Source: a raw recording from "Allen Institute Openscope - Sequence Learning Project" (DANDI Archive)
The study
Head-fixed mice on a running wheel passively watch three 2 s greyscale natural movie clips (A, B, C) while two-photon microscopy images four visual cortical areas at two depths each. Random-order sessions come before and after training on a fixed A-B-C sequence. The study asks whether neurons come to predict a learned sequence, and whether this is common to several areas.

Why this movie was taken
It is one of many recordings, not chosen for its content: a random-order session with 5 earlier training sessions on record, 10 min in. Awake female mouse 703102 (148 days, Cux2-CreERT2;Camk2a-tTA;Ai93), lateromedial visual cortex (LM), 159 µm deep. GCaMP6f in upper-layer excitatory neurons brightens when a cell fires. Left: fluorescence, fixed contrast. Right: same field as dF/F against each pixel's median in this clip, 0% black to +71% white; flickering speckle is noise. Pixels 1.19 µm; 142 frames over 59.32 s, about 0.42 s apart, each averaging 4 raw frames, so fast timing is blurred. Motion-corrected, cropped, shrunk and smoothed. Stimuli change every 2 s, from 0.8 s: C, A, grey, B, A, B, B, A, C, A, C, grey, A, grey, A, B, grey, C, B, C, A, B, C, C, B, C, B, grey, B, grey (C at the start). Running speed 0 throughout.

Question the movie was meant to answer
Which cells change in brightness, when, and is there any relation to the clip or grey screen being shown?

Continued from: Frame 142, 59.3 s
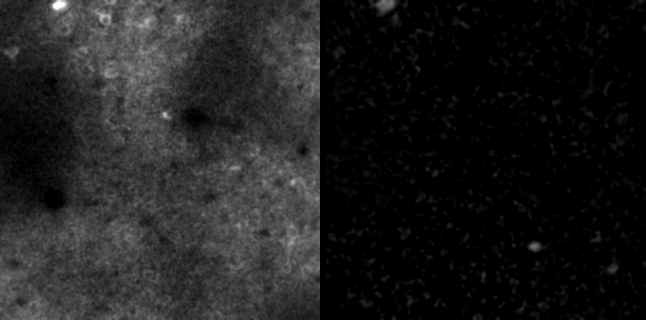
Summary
Layer 2/3 excitatory neurons in LM, driven by V1 and other inputs, fire sparsely; GCaMP6f reports their spikes as brief calcium rises. In this resting mouse, small groups took turns as the images changed. C drew in a central neuron early, then the top, upper and below-centre cells (1.7 to 2.1, 17.7 to 18.1, 51.7 to 52.2 s). A recruited a neuron right of centre, then a lower-left neuron and one below the upper C cell about 1.4 s in (4.2, 16.0, 26.1, 42.1 s). B recruited a lower-left onset cell (7.2, 13.0, 31.1, 53.0 s), then a bottom-left corner neuron (7.6, 31.6, 49.6 s), and finally a neuron low and right of centre (8.8, 14.7, 32.8, 50.9, 58.9 s). Strength varied several-fold, and some cells skipped passes. Grey was mostly quiet, but some neurons fired strongly in it (5.5, 6.3, 24.0, 56.0 s). Neuropil usually rose about half a second into B and often C, by 2 to 3%, probably from summed visual input. In strong bursts calcium also filled dendrites, which usually cleared before somata.

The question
Largely answered for this minute. Several neurons brighten at repeatable moments within a clip, whatever came before it. The late-B neuron and the B corner neuron were active in all nine B showings, the late-A pair in all seven of A, and the top, upper and below-centre C cells in all nine of C; the B-onset cell managed eight of nine. At the same delay into other clips these cells were nearly always silent. In V1, too, responses to repeated movies are fixed in time but vary in size across weeks (PMC8397750). Grey usually quiets the field (33.7, 55.5 s). However, the C top cell also fired 1.1 to 1.2 s into grey at 5.9 and 56.0 s, near its usual delay in C, and the lower-left neuron that burst in grey at 5.5 s burst again in one B (13.5 s), so neither follows the clip strictly. Frame averaging blurs onsets. The late-B cell fired before A, B, C and grey alike, and the one A-B-C run evoked nothing extra, so nothing here shows prediction or an effect of training.

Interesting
1. A short process right of centre brightens without a soma in B at 8.0 and 37.4 to 38.3 s, and as C gave way to B at 48.8 s. It is probably a dendrite of an out-of-plane neuron, carrying either back-propagating spikes or local input. I am fairly sure it is a neurite, but three sightings at different delays do not tie it to one image. Volumetric imaging of soma and branch together would distinguish these.

2. At 54.3 s the right-edge neuron, about six weaker somata and lower-field neuropil rise together, then mostly fade within one frame. The group mixes cells that otherwise fire at other times, including one from early A. Shared input or a brief arousal change could explain this; sideways movement was negligible, but a focus shift is not excluded. Confidence is low. Pupil and face video, with a calcium-independent label, would test it.

3. The top-edge soma stays very bright throughout, and each clear rise begins in grey or within a frame of its end (6.7, 24.0, 56.8, 59.3 s). Its burst at 24.0 s filled dendrites, so it is a live, spiking neuron, perhaps with excess indicator. Four events are too few to call it grey-driven. More grey periods, targeted electrical recording and checking for nuclear indicator would help.

